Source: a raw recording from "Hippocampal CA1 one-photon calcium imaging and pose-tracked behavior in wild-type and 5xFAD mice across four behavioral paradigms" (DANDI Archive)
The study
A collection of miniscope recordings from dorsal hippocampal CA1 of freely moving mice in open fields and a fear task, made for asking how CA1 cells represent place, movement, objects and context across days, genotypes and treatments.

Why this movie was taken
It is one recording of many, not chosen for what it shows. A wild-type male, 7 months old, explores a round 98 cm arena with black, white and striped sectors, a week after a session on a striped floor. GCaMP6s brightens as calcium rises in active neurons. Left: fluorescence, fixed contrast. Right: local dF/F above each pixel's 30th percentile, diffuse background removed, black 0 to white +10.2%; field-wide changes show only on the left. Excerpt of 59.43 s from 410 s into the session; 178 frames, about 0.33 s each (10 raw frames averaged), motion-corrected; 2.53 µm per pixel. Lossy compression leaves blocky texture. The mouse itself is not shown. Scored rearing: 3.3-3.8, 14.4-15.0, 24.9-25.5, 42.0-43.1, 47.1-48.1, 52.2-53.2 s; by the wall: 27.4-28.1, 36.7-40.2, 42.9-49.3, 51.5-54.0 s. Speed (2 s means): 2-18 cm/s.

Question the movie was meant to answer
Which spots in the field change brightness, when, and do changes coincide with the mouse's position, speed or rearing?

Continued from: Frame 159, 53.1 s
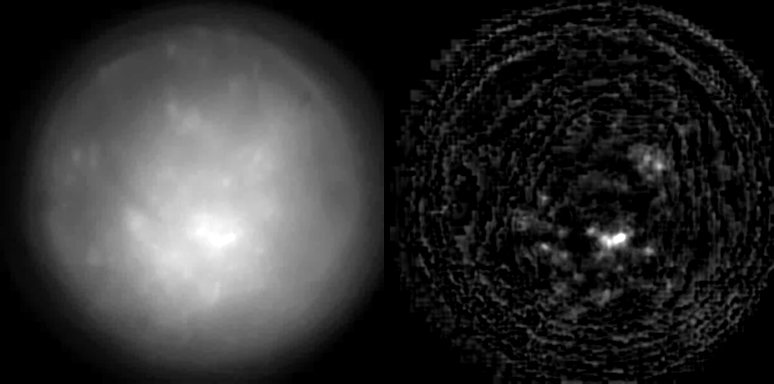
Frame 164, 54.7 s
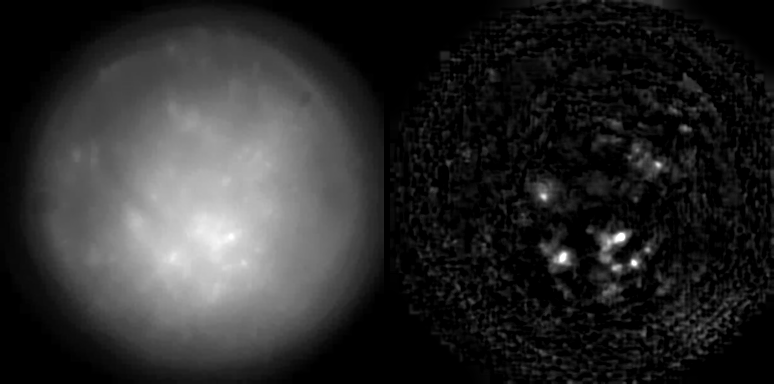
CA1 recruits several more cells as the rear ends (53.2 s) and wall contact finishes (54.0 s), while the long-lasting core slowly gives way. Two of them appear to be cells from the opening seconds, returning at the same spots after nearly 50 s of little or no signal. One, on the far side of the core, is compact by 53.4 s and climbs to 54.7 s, suggesting repeated spikes outpacing calcium clearance. The other, close to the core, appears by 54.4 s and is strong one frame later, as an older neighbour fades. Another cell, nearer the field centre, brightens more gradually and gains a halo, probably neuropil, and a small source below the core grows from 53.7 s.

The core's dimmer end declines first, again as if one touching cell quiets before its partner. In the hazy patch, one spot sharpens at 53.4–53.7 s and then eases, supporting a soma within active neuropil.

The rim arcs weaken overall while these cells keep rising, and several stand out in raw fluorescence, favouring real calcium. Recruitment starts before contact ends and continues after it, so changing place or speed fits better than contact alone. The return of two earlier cells is what spatially tuned cells could do on revisiting a region, but their firing starts before the mouse re-enters the sector where it began.

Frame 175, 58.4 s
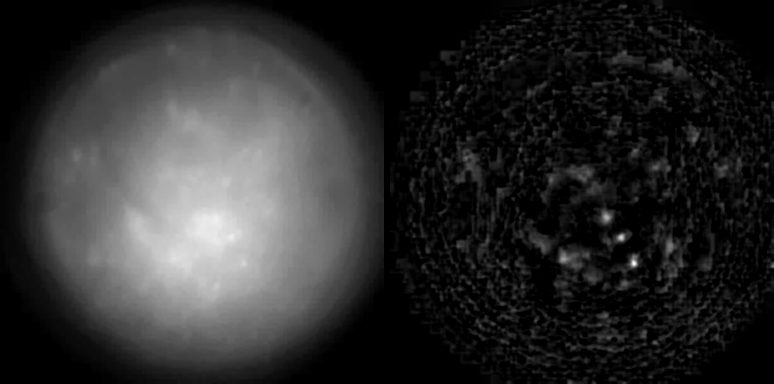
CA1 lets the ensemble recruited around the last wall contact run down over about three seconds while one new cell comes on, with no rearing or wall contact scored. The cells quiet at different times. The haloed cell nearer the field centre fades first and is nearly gone by 57.1 s, while the compact cell below the core strengthens until about 55.4–56.1 s and is still visible at 58.4 s. The core loses its dimmer companions by 57.1 s, leaving one shrinking bright end, so that cell probably fired longest and is now mostly clearing calcium.

The cell on the core's far side softens into haze after 57.1 s, and the raw glow of the whole field rises about 4–5% by 58.1 s, so defocus or that shared change may add to the decline. The source that appears beside the core at 57.1 s and strengthens against this trend is more likely a real burst.

The two cells that had also been active in the opening seconds are at their brightest now, and the mouse is back in the black sector where it began (55.2–58.3 s). That fits place tuning, though they stayed dim in brief visits to this large sector between those times and were already firing before this entry. The mouse also speeds up from about 6 to 16 cm/s, so speed remains possible for the other handovers.

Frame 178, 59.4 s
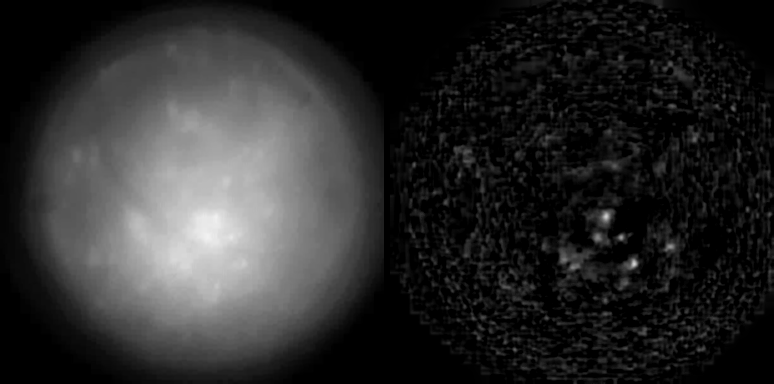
CA1 ends the excerpt still handing activity between neighbours, with no rearing or wall contact scored. Of the three compact central cells, the middle one dims steadily, as expected if it has stopped firing and is clearing calcium, while the cells on either side of it stay active. A new source beside it is faint at 59.1 s and distinct at 59.4 s, probably a neighbour starting to fire, though two frames cannot establish a sustained burst. A separate cell farther out is strongest at 59.1 s and already easing.

The diffuse patches beyond the central group thin out, probably as neuropil quiets. The curved band there appears only at 59.4 s, so slight tissue shift is a better explanation than activity.

Across the excerpt, local ensembles turned over with and without scored behaviours, and no cell responded at more than three of the six rears. The glow of the whole field did rise around all six, but evenly out to the rim and beginning beforehand. Two of the opening cells returned late, when the mouse was back in its starting sector, which hints at place tuning; a full test needs the track.

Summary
CA1 pyramidal cells, normally held mostly quiet by inhibition, fire in bursts; calcium enters and GCaMP6s brightens, then fades over a second or more. Throughout this minute only a small, changing set of probable pyramidal cells was active. At 0.0 s, roughly ten sources formed loose groups, most of which gave way to others within seconds. A compact cell burst near 22.2 s and an adjoining group dominated until about 27.5 s. Another central cell, bright from 31.6 s, stayed detectable for about 16 s until it merged with a later burst, so it probably fired repeatedly. A staggered chain followed during wall contact from 36.7 s, then a hazy local surge peaked near 41.6 s. The strongest event built from 47.3 s, near a rear's onset, into a merged core at 49.4 s, then shrank unevenly over about ten seconds. From 53.4 s two cells from the opening ensemble became active again. By 59.4 s a few modest central sources remained. Cells turned over locally, without a synchronous burst; separately, the raw glow of the whole field rose and fell by up to about 14%, evenly from centre to rim.

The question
The movie answers this partly. It shows clearly which spots change and when.

Rearing: no cell responded consistently. Among 141 sources, none rose at more than three of the six rears, about what shuffled times give, and the activity near 24.9 and 42.0 s began before the rears. Only the rear at 47.1 s came with a clear jump in onsets. The whole-field glow, however, rose around all six rears, by 2.5–8% at the centre, beginning before most of them (p about 0.02–0.04 against shifted times). It is as strong at the rim, so it may be focus, blood volume or shared background, all known sources in this kind of imaging (PMC5871355). Other movies of the dataset gave mixed signs.

Speed: two-second means relate only weakly to the number of active sources (rank correlation −0.26, p 0.03 uncorrected) and to the glow (0.46 when it lags by 0.7 s). In another session of this mouse the glow follows speed closely (0.89).

Position: wall contacts overlapped with different ensembles. The first and last stays in one black sector (0–4.4 and 55.2–58.3 s) shared two cells that were otherwise nearly silent, but shorter stays between did not recruit them. Sectors are coarse and six rears are few; the full track is needed.

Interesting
1. The core from 47.3 s outlasted its rear by about ten seconds, longer than GCaMP6s decay alone should allow. It could be continued firing in a place field, or plateau-driven formation of a new field (a guess). Confidence in prolonged activity is moderate, as both displays clip its peak; in the mechanism, low. Test it by comparing that cell's activity before and after, at the same location.

2. Two cells fired at 0–5 s and again at 53–59 s with almost nothing for 40 s between, near the same sector. They could be place cells revisited. Confidence is high that the spots are the same, low that place is the cause, since they fired before re-entry. Test it with tracked position across the whole session.

3. Neighbouring sources were often active together (mean correlation 0.55 within 25 µm, 0.25 at 25–40 µm, near zero beyond 60 µm). Light spreading between sources is the simplest explanation, since two-photon work in freely moving mice found no local clustering of place cells (PMC12933062). Confidence that neighbours are separate cells is moderate, that the clustering is biological low. Test it by demixing sources, ideally with two-photon imaging.

4. Hazy patches several soma widths across surged locally, notably at 41.0–42.3 s. They could be neuropil or deeper cells driven by common input. Confidence is low to moderate. Test it, and the whole-field glow, with a static reference label and simultaneous field-potential recording.

